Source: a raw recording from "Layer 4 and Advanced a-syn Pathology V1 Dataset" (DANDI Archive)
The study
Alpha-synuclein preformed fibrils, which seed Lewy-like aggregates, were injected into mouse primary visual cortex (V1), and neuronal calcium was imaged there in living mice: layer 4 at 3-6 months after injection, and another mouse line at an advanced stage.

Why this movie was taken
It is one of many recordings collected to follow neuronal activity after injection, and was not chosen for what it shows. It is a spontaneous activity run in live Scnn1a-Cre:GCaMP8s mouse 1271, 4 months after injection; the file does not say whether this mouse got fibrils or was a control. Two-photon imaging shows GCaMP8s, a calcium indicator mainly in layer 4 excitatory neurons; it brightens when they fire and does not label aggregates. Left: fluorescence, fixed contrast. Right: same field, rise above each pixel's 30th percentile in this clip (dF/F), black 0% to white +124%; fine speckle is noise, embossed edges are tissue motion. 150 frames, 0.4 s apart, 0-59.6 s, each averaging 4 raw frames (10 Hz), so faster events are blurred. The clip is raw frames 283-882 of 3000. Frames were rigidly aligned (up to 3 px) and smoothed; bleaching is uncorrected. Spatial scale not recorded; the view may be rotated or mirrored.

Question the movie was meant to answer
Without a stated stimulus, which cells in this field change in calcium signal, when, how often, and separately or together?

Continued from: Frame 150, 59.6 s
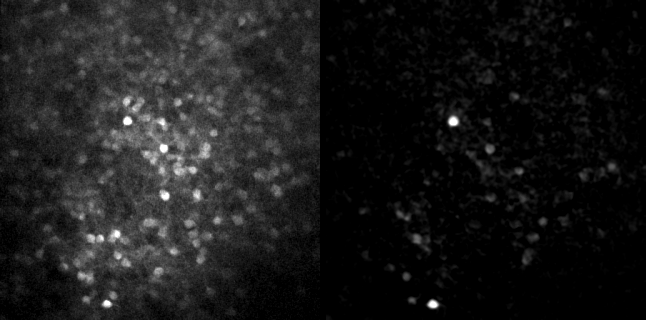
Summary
Layer 4 excitatory neurons of V1 report firing here because spikes admit calcium, which GCaMP8s binds before pumps and buffers clear it. Thalamic input, recurrent excitation and unlabelled inhibition probably set who fires, but none was measured. Activity was sparse and kept changing membership. At 0.0 s one central neuron was off-scale and a few others were raised; it decayed over several seconds and rose again near 9 s. Near 17 s two lower neurons burst, the earlier set faded almost together and the tissue began to jitter more. A different set followed, enlarged from about 14 to 25-30 raised cells between 31 and 40 s, and largely ended near 42 s; two long bursts were over by about 43 s. A third, partly overlapping set followed: distant cells peaked together near 46 s, and a lower-edge neuron and one in the upper left ended the clip off-scale. Rapid rises and slower declines fit bursts, with prolonged signals probably maintained by repeated spiking. Neuropil rose and fell without recruiting most somata, but some abrupt falls were even, field-wide dimming.

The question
The movie answers this in part. About 130 of 322 measured sites rose clearly for at least 0.8 s; 70 had one such bout and 59 had two or more, typically about 2.4 s long. Large onsets were mostly separate: no frame held more than three, which shuffling the same cells also produces, so the near-joint onsets (17.2, 34.8 and 45.2-46.0 s) may be chance. Pair correlations were small but positive (mean 0.04, against zero when shuffled) and similar at all but touching distances, so a weak common drive or shared brightness changes remain possible. Some cells returned repeatedly: the lower-edge neuron still off-scale at 59.6 s was also strong at 41.6 s and moderate at 27.2 and 35.2 s. No field-wide somatic synchrony appeared. Weak events, tissue motion and 0.4 s averaging limit the counts and timing. The unknown treatment prevents any conclusion about pathology.

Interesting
1. The active set changed abruptly near 17 s and again near 42 s: of 131 active sites, 90 were active in only one of the three periods and four in all three. The fine texture outside somata changed at the same times, and jitter rose at the first. A switch of arousal or running could do this; so could a small focus shift, though quiet somata kept nearly the same shapes and off-scale bursts are too large for that. The change is secure, its cause is not. Another mouse's run in this dataset shows similar switches. Test with pupil and running, all 3000 frames and volumetric imaging.

2. Some close cells appeared to take turns (two touching cells in the left cluster near 7-9 s; two lower-edge cells about two soma widths apart near 46-48 s). This is not a general rule: over the whole minute both pairs were positively correlated. Confidence that it is more than chance is low. Test neighbour correlations against distance-matched shuffles, then perturb interneurons.

3. Neuropil nearly vanished at 41.6, 49.2 and 58.0 s while strong somata persisted. At 41.6 and 58.0 s the whole field, silent somata included, dimmed almost evenly, so motion, focus or brightness is the likelier cause. The rise at 7.6-9.2 s was uneven across the field and the better candidate for real neuropil activity. Test with a calcium-insensitive reference label and simultaneous local field potential.

